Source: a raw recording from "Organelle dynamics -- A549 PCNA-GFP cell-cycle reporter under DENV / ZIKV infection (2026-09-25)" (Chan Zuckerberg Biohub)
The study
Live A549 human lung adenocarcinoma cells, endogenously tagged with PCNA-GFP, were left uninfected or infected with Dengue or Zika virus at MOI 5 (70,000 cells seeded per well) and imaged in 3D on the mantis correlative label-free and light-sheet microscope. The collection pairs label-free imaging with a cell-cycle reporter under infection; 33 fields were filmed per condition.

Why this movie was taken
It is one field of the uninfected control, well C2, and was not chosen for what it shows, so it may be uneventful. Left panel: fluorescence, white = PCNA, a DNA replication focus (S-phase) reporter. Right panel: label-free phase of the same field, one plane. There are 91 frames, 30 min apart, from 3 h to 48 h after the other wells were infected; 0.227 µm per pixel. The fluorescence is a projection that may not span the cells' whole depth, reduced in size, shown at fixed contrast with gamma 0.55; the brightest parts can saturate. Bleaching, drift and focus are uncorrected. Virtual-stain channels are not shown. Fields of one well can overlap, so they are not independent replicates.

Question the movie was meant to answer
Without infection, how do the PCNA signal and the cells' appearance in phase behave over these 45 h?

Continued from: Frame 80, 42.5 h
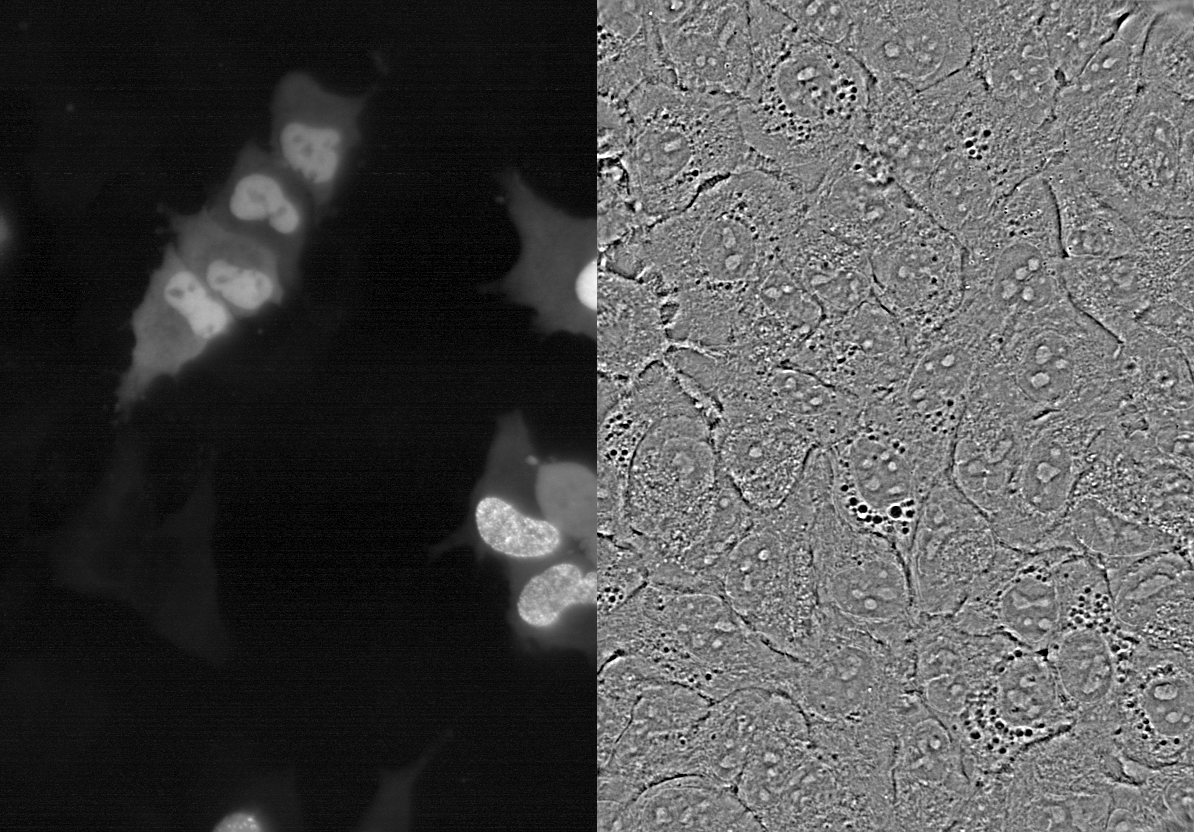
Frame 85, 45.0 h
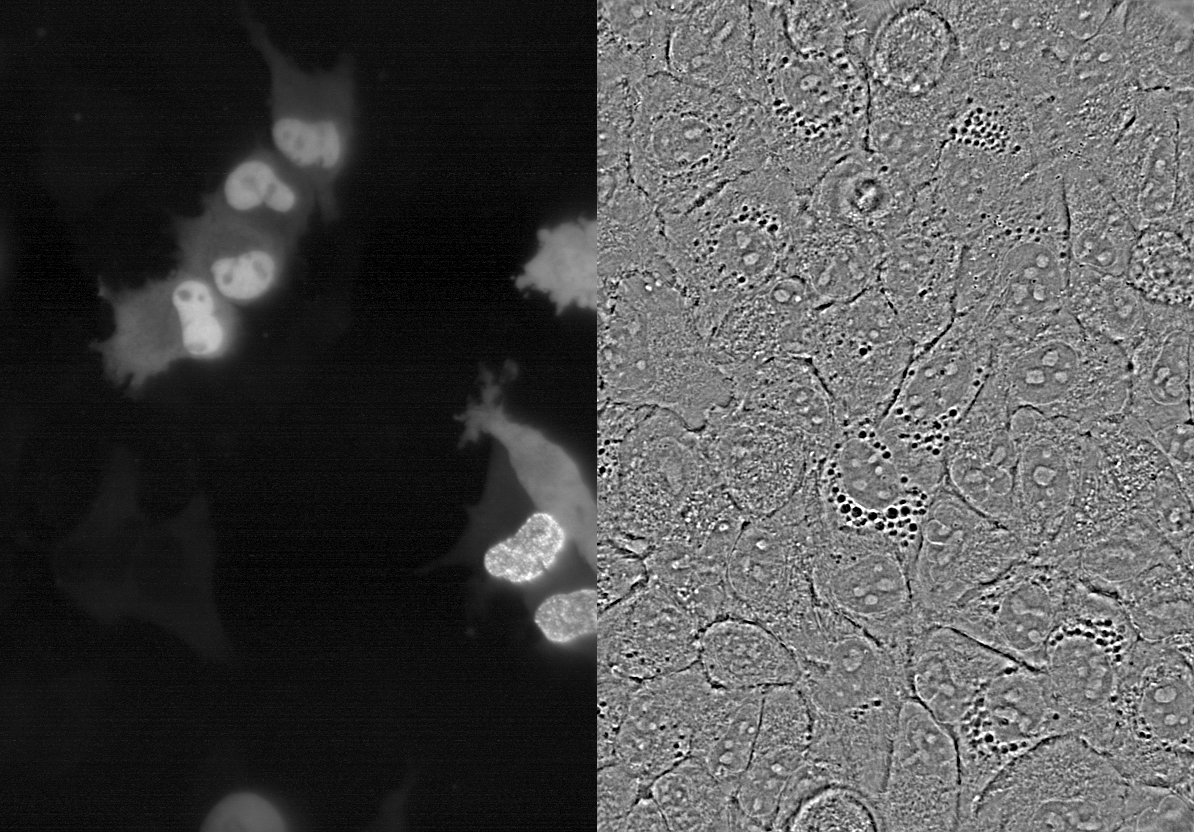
The right-edge cell, the notched cell's other daughter, completes G2 and enters mitosis. Its nucleus is intact and diffuse through 43.5 h, but at 44.0 h PCNA fills a round cell, about 2 h after replication ended and about 30 h after its mother's envelope opened. By 45.0 h a smaller, spiky cell is respreading, probably one daughter, with its sister out of view. The labelled cell at the lower edge loses its foci by 43.0 h and keeps an intact, bright nucleus at 44.0 h. By 44.5 h its PCNA is dim and spread through the cell, and phase shows it round at 45.0 h. It has entered mitosis after a G2 of only about 1.5 h.

The lobed pair's foci sharpen around the rim, consistent with mid-to-late S. The notched lineage's newest daughter extends a ruffled protrusion; its nucleus may lie beyond the edge. The granddaughters stay focus-free, the older pair's G1 now about 8 h, so their mother's short G1 was not inherited.

An unlabelled cell rounds near the top at 45.0 h, and perinuclear droplets keep accumulating. Uninfected cells thus still cycle in a closed sheet, with G1 varying most in the few labelled families.

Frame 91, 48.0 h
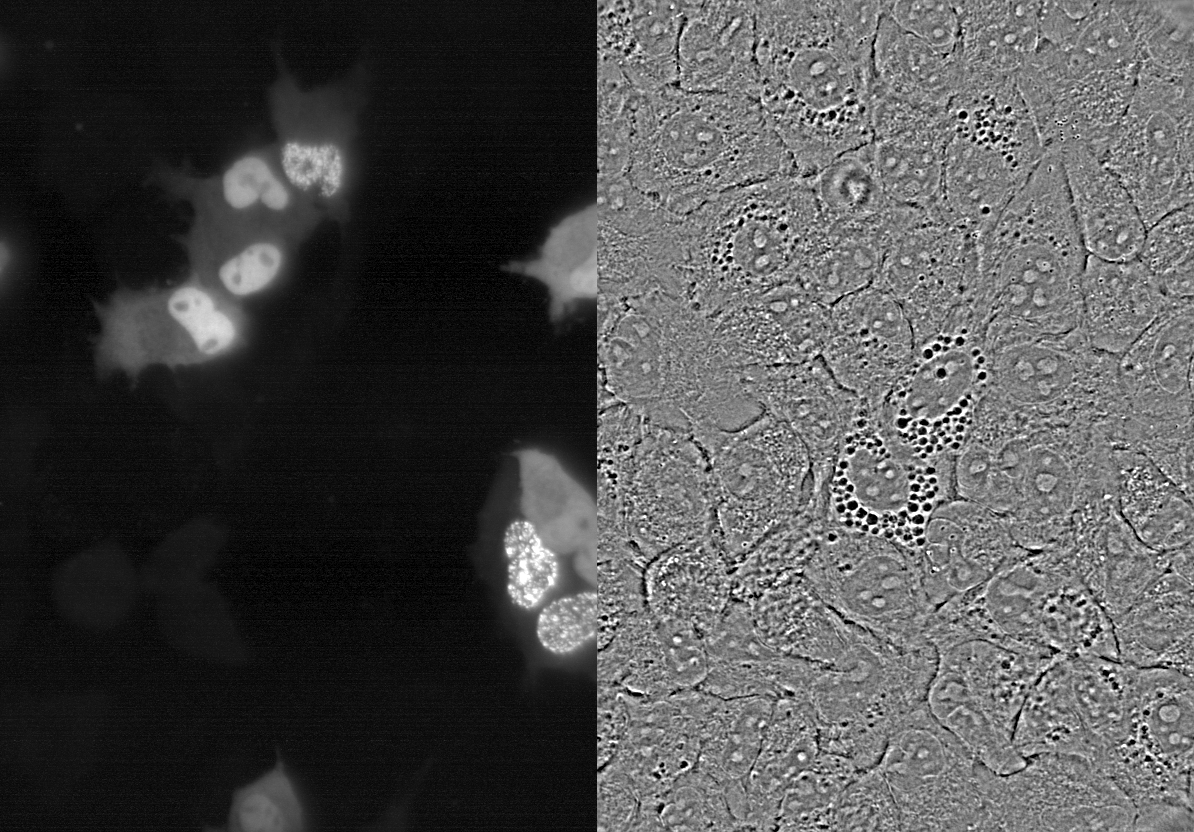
One upper-left granddaughter starts replicating DNA: its smooth PCNA-GFP becomes mottled by 46.5 h and clearly focal by 47.0 h. It belongs to the older pair, born by 37.0 h, so its G1 lasted about 9.5 to 10 h, nearly twice its mother's. The other three stay diffuse, including its own sister, so the near-synchronous S entry of the mother's generation is not repeated to the half hour.

In the lobed pair, the upper nucleus gathers PCNA into larger, brighter foci, consistent with late S about 14 h after onset. Its partner retains finer foci, fitting its later start.

The lower-edge cell is blebbed and smaller at 45.5 h, and a nucleus stands out from 46.0 h. A second labelled body beside it at the edge is probably its sister, so mitosis was completed. The right-edge daughter also flattens. An unlabelled lower-right cell rounds at 46.5 h and is paired by 47.0 h. At lower left, one faint cell contracts at 47.0 h and is two bodies by 47.5 h, and its neighbour rounds by 48.0 h. Their weak signal is lower over the interphase nuclei than over the cytoplasm, so it is probably not PCNA.

Droplets now ring two central nuclei, probably as lipid storage continues. Division therefore persists in crowded, uninfected cells to the end.

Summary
A549 cells copy their DNA using PCNA clamps, whose arrangement reports cell-cycle phase: diffuse in G1 and G2, focal in S, and spread through the cell once the nuclear envelope opens. Three labelled cells finished S phase abruptly at about 11.0, 11.5 and 15.5 h. Each divided after a G2 of roughly 2 to 3 h, by 14.5, 14.5 and 19.0 h. Captured PCNA signal fell steeply in mitosis but almost recovered within about an hour, so the protein was not destroyed. Daughters rebuilt focus-free nuclei, consistent with PCNA re-import. The upper-left sisters began S phase at 19.5 to 20.0 h, replicated for about 14 to 16 h, and divided by 37.0 and 38.5 h, giving full cycles of 22.5 and 24.5 h. The notched cell's daughters spent about 10 and 12 h in G1 and re-entered mitosis after cycles of about 27 and 30 h. The third family's pair spent about 15 and 16.5 h in G1. One granddaughter began S phase by 47.0 h. Cells without visible PCNA-GFP also divided throughout. Meanwhile the sheet closed its upper gap by about 35 h, and one labelled cell probably died around 20 h.

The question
The movie answers this partly. Uninfected cells keep cycling: diffuse PCNA becomes focal, foci eventually become large and sparse, then disperse within about half an hour to an hour, roughly 1.5 to 3 h before mitosis. The frames at 11.0 to 14.5, 19.0 to 20.5 and 33.5 to 38.5 h show this best. Focus size alone does not give S-phase position, since nuclei entering S here began coarse, became finer, and coarsened again late. In phase, dividing cells round up on retraction fibres, lose nucleolar outlines and respread as pairs; the sheet closes and some cells accumulate droplets. Only a few related families are clearly labelled, several leave the field, and this is one field, so it gives no population rates or infection comparison.

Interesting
First, G1 varies from about 5 to 16.5 h between families, whereas sisters enter S within 0.5 to 2 h of each other in the first generation, S phase stays near 14 to 16 h and G2 near 1.5 to 3 h. A granddaughter also waited longer than her mother did. Inherited p21 could set this, since damage in a mother's S phase raises p21 in her daughters' G1 (PMC5364389), or crowding could. I am fairly sure of these timings because each nucleus was followed from birth, but there are only three families. Tracking many families with a CDK2 sensor at controlled densities would test it.

Second, large droplets mostly vanish from the centre by about 12 h, then droplets accumulate in several cells and ring two adjacent central nuclei by 48.0 h. Their total area falls from about 23 µm² to under 10 µm², then climbs to about 90 µm², although phase contrast also rises and may inflate this. This is probably uneven lipid storage; the two cells' relatedness is unknown. BODIPY staining, lineage tracking and medium replacement would help, and matter because dengue capsid protein gathers on lipid droplets (PMC2760139).

Third, many dividing cells show no nuclear PCNA-GFP, so low signal does not mean quiescence. In the faint lower-left cells at 32.5 to 36.0 h, nuclear signal above background is only about half or less of the cytoplasmic signal, the reverse of labelled G1 cells. It is therefore probably autofluorescence, and these cells lack or silence the tag. PCNA immunostaining, EdU labelling and genotyping of sorted cells would test this.

